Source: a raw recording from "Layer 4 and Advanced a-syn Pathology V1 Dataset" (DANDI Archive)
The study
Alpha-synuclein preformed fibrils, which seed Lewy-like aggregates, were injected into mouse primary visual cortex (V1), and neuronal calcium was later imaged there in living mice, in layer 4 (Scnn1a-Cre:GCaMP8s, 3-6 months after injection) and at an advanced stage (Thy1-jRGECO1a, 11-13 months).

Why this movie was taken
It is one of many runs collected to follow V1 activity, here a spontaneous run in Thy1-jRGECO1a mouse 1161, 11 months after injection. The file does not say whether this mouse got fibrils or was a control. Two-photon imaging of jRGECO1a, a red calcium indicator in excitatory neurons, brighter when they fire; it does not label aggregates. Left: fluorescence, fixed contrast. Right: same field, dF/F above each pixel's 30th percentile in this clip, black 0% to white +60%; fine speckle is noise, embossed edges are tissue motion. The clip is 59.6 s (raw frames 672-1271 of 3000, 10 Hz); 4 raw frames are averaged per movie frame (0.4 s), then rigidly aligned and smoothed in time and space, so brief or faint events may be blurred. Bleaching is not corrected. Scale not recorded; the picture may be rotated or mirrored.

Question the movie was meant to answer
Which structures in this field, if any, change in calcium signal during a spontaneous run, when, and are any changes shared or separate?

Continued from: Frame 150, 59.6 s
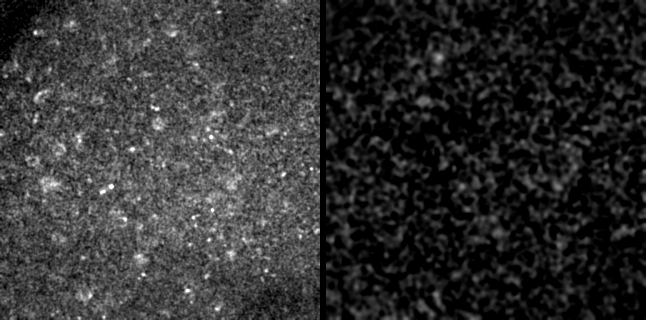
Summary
Excitatory neurons in this visual cortex field fire sparsely, while the neuropil around them lifts three times. Spikes admit calcium, which brightens jRGECO1a; buffers and pumps then return it to baseline. Brief transients halve within about 1 s here, but the strongest cells take 1.5-2 s or more. jRGECO1a's half-decay in mouse V1 is 0.1-0.4 s [PMC6181368; PMC4846379], so their spiking probably tapers off. Until about 25 s, somata brighten briefly and mostly separately.

From 25.6 to about 31 s several cells overlap but are staggered: a lower-left soma leads, an irregular left cell reaches the dF/F ceiling by 27.2 s, and an upper-left body peaks as it declines. The neuropil rises across the field to about 14%, falling after 30.8 s. A compact lower-right neuron peaks at 30.4-32 s, a neuron right of centre near 34.8 s, and three separated neurons rise and fall nearly together at 40.0-41.2 s with a 6% neuropil lift. The lower-right neuron stays raised from about 41 to 52 s, peaking at 43.6 and 49.6 s. A third neuropil lift, about 8%, accompanies the crescent-shaped soma's rise near 58 s.

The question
The movie answers this partly. A minority of cell bodies clearly change, roughly 20 of about 54 soma-sized structures and at most about eight at once. Clear examples are the irregular left cell (27.6 s), the upper-field soma (32.8 and 42.0 s), the lower-right neuron (30.4-33 and 43-52 s) and the trio. Most somatic changes are separate; the episode around 25.6-31 s overlaps without common timing, and only the trio rises and falls closely together. The neuropil changes are shared field-wide. Motion distorts the start of the first two, but they persist after the bright specks regain contrast, and the third occurs without defocus, so they are probably real activity. The specks themselves show no convincing transients, although cells beside them do. With smoothed 0.4 s frames and one minute, a common source is not established, and unknown treatment prevents any link to synuclein.

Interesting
1. A few neurons fire repeatedly: the lower-right cell (17.6, 30-33 and 41-52 s) and the lower body of the upper-field pair (4.8, 12.4, 18.4, 23.6, 31.2 and 33.6 s). They may be unusually excitable or privately driven. I am confident of the repetition, not its cause. Longer recordings and targeted patch recording could test this, with post-mortem phospho-synuclein staining to see whether they bear aggregates.

2. The first two neuropil lifts begin just as the specks lose contrast, about 26 and 39 s, so the animal may have moved. Arousal could then drive the cortex, although in the dark locomotion modulates fewer V1 excitatory neurons than during visual stimulation, 28% against 47% [PMC5030095]. Two other clips of this dataset, one from another mouse, also pair defocus with neuropil rises of about 20%. I am moderately confident the lifts are neural, less so about arousal. Running-wheel and pupil records, multi-plane imaging and a calcium-insensitive reference would separate these.

3. Many specks stay bright through quiet and active periods. jRGECO1a accumulates in lysosomes in an unresponsive form [PMC4846379; PMC6181368], and age-related lipofuscin is also possible in an old mouse. I am fairly sure they do not report spiking, but unsure of their identity. Spectral imaging, mice without indicator, and LAMP1 staining could distinguish these.

